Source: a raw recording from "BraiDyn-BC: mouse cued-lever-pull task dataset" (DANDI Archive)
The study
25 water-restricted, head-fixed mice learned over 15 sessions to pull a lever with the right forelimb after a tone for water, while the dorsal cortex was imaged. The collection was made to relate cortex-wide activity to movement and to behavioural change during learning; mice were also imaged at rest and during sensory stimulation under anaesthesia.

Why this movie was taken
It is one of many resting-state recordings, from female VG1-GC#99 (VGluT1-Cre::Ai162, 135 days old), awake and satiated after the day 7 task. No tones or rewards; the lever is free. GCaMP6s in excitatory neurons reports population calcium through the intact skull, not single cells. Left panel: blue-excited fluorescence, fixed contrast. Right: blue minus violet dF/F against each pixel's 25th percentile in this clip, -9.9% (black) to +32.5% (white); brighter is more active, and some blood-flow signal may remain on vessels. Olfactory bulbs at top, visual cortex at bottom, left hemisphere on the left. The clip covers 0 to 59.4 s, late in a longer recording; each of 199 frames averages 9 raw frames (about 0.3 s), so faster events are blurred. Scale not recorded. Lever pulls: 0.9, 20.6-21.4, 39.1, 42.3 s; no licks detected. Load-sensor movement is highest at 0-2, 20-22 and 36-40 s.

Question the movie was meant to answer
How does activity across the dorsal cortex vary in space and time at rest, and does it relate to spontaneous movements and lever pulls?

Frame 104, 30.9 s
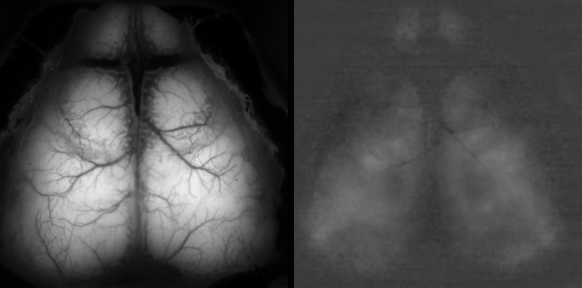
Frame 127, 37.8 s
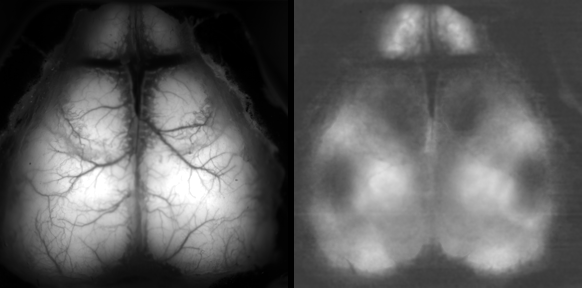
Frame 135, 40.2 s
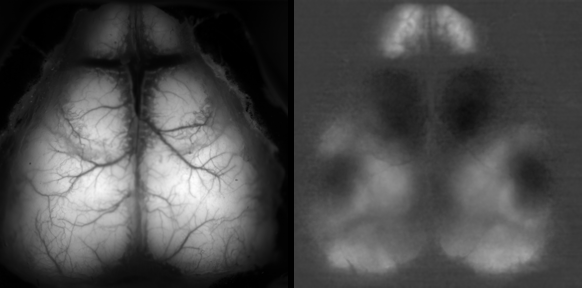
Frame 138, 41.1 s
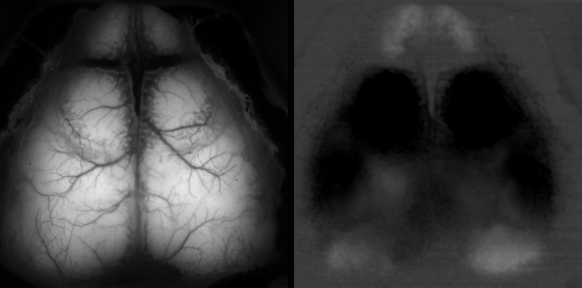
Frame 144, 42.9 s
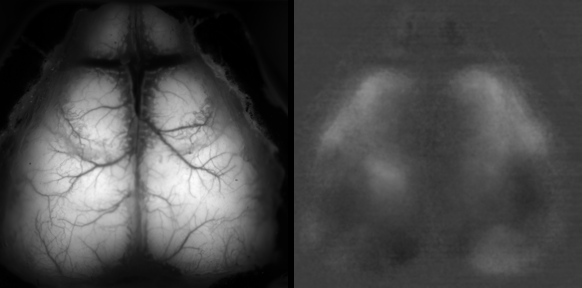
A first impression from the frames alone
Islands left weak inside each movement wave are where the post-wave trough starts and spreads. Seen: at 37.8-39.0 s four compact areas stay low while surrounding cortex is at its most active. By 40.2-40.5 s the same four areas are the deepest lows, and by 41.1 s the lows have widened into the frontal and lateral trough. The first wave does the same (islands at 1.5-1.8 s, wider at 2.4 s, merged at 3.3 s). In the second, medial frontal islands are visible at 20.1 s and the trough is full by 21.9-22.2 s. The notes treat islands and trough separately. Inference: they may be one process, an early local suppression (inhibition or loss of drive during whisking or movement) that spreads outward. Alternatively, a local blood response starts early there and is over-corrected, since the uncorrected dip is known to be smaller.

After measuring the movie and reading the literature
Weak cortical islands need not seed the trough
In one mouse, four patches that look like whisker areas brighten less than their surroundings during three movement bouts; the later dark trough seems to grow out of them, but most of that can come from their lower starting level and the blood-flow subtraction, although a spread lasting about one movie frame cannot be excluded.

What could not be tested comes first: the raw 30 Hz blue and violet channels, whisker video and a per-pixel blood correction were not available. One test I had relied on failed its control: the model of cortex falling in place fits just as well after an outward delay is added to the data.

In 3 of 3 movement waves of this clip, four compact patches, two medial frontal and two lateral, brighten less than the rest of cortex. At frame 129 the difference is -10.5% corrected and -6.7% in blue alone, so blood correction does not create it. The patches are not silent: they stay 7-9% above reference. Outside the waves they correlate as one network. Their layout suggests barrel cortex and its frontal partner; that naming is inferred, and whisking is untested. Known work fits: running hyperpolarises barrel cortex, and most superficial whisker-motor units fire less during whisking.

The patches cross zero 0.4-0.96 s before cortex 32-45 pixels away. Most of this is expected if each pixel falls in place from its own start to its own end level (0.31-0.90 s). Half-fall gaps are 0.16, 0.09 and 0.06 s, and timing ranks with front-back position. Against my reading: changing the window moves the gap up to 0.27 s in wave 1 and 0.40 s in blue in wave 3, with distance effects up to 0.62. An injected 0.3 s delay gives gaps of 0.25-0.33 s. Only wave 2 disfavours such a spread; waves 1 and 3 cannot decide.

Across 37 peaks in six movies, the island mask is low at the trough after 16 of 25 low-island peaks and 8 of 11 bright-island peaks, so weak islands do not foretell a low trough. But the mask crosses zero early in 23 of 32 falls, and its peak level does not predict the lead (rho 0.04).

The trough's shape owes much to the violet signal: 81%, 61% and 55% of map variance at three troughs. Past blue activity, fitted outside the wave, predicts violet (r 0.82 and 0.71) but only about half its rise in the islands. A blue dip of -3 to -5% remains at frame 138 and may be neural.

Processing could produce part of this. The 25th-percentile reference sets zero, and so the crossing order. Unit subtraction can deepen the trough. Nine-frame averaging hides faster spread, clipping flattens trough depth, violet was rebuilt from an 8-bit display, and one minute holds three waves. Averaging or projection would not make the blue islands.

The pattern repeats in both other movies of this mouse; four clear islands appear in 0 of 3 other mice. The source-paper passages read do not report it.

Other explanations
A. Local suppression spreading outward from the islands: about 12%. For: earlier zero-crossing in 3 of 3 waves, in blue too; partial distance effect up to 0.62 in wave 1 (corrected) and 0.39 in wave 3 (blue); half-fall gap up to 0.40 s in blue; earlier crossing in 23 of 32 falls. Against: wave 2 half-fall gaps 0.01-0.09 s in every window; wave 3 corrected partial effect -0.16 to 0.17; troughs equally low after bright-island peaks (8 of 11).
B. Islands and trough both blood over-correction: about 8%. For: violet share at troughs. Against: islands are -5 to -8% in blue; at frame 129 violet gives 1% of the spatial variance.
C. A frontal-weighted neural undershoot after movement, independent of the islands: about 14% as the main cause, plausible as a contribution. For: blue stays at -3 to -5% at frame 138; at a correction weight of 0.6 frontal and lateral ROIs reach -7 to -8%. Against: blue depth is similar in frontal, lateral and parietal ROIs; the weight is poorly determined (slope 0.61, inverse slope 3.6, r 0.41).
D. Display or motion artefact creating the islands: about 1%. The floor clips only troughs.

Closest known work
Nearest: PMC5883328 (passages opened). Wide-field voltage imaging in excitatory neurons: running only hyperpolarises barrel cortex, while limb sensorimotor and auditory cortex depolarise and then hyperpolarise. Same: barrel cortex is the low area during movement. Differs: voltage, running, no medial frontal island, no trough origin; in our clip the ovals stay above reference. Left as new: only the paired medial frontal-lateral pattern in calcium in one mouse.
PMC5196025 (passages opened): 67.6% of L2/3 whisker-motor units fire less during ongoing whisking, and inactivating barrel cortex lowers wM1 activity. Same: a possible reason both islands are weak. Differs: electrophysiology, no maps; whisking not measured here.
PMC10120783 (passages opened): after motorised, not spontaneous, locomotion stops, calcium activity decreases, particularly in lateral M1 and medial M2. Same: post-movement frontal low. Differs: forced walking, no island origin.
PMC8285666 (not opened; abstract opening seen): transient reduction of orofacial sensorimotor cortex in a whisker-lick task.
PMC6608481 (S1-M1 maps; title from the source paper's references): not available.

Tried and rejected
In-place model fit (r 0.80-0.95) as proof against spread: rejected, it fits injected spread equally well.
Level at the peak as predictor of the zero-crossing lead across movies: rho 0.04 over 32 falls (0.43 same mouse, -0.47 other mice), so the level account is not shown beyond the three main waves.
First medial frontal ROI fell on the midline; redone.
Correction weight from vessel contrast: slope 0.61, r 0.41, negative in parenchyma; illustration only.
First half-fall windows included rising phases; replaced and varied.
Automatic events merged multi-peak bouts; their half-fall values are not used.
The violet-versus-corrected lag (0.6 s) is partly circular, because violet was computed as blue minus corrected.
Searches for violet over-correction found nothing direct.

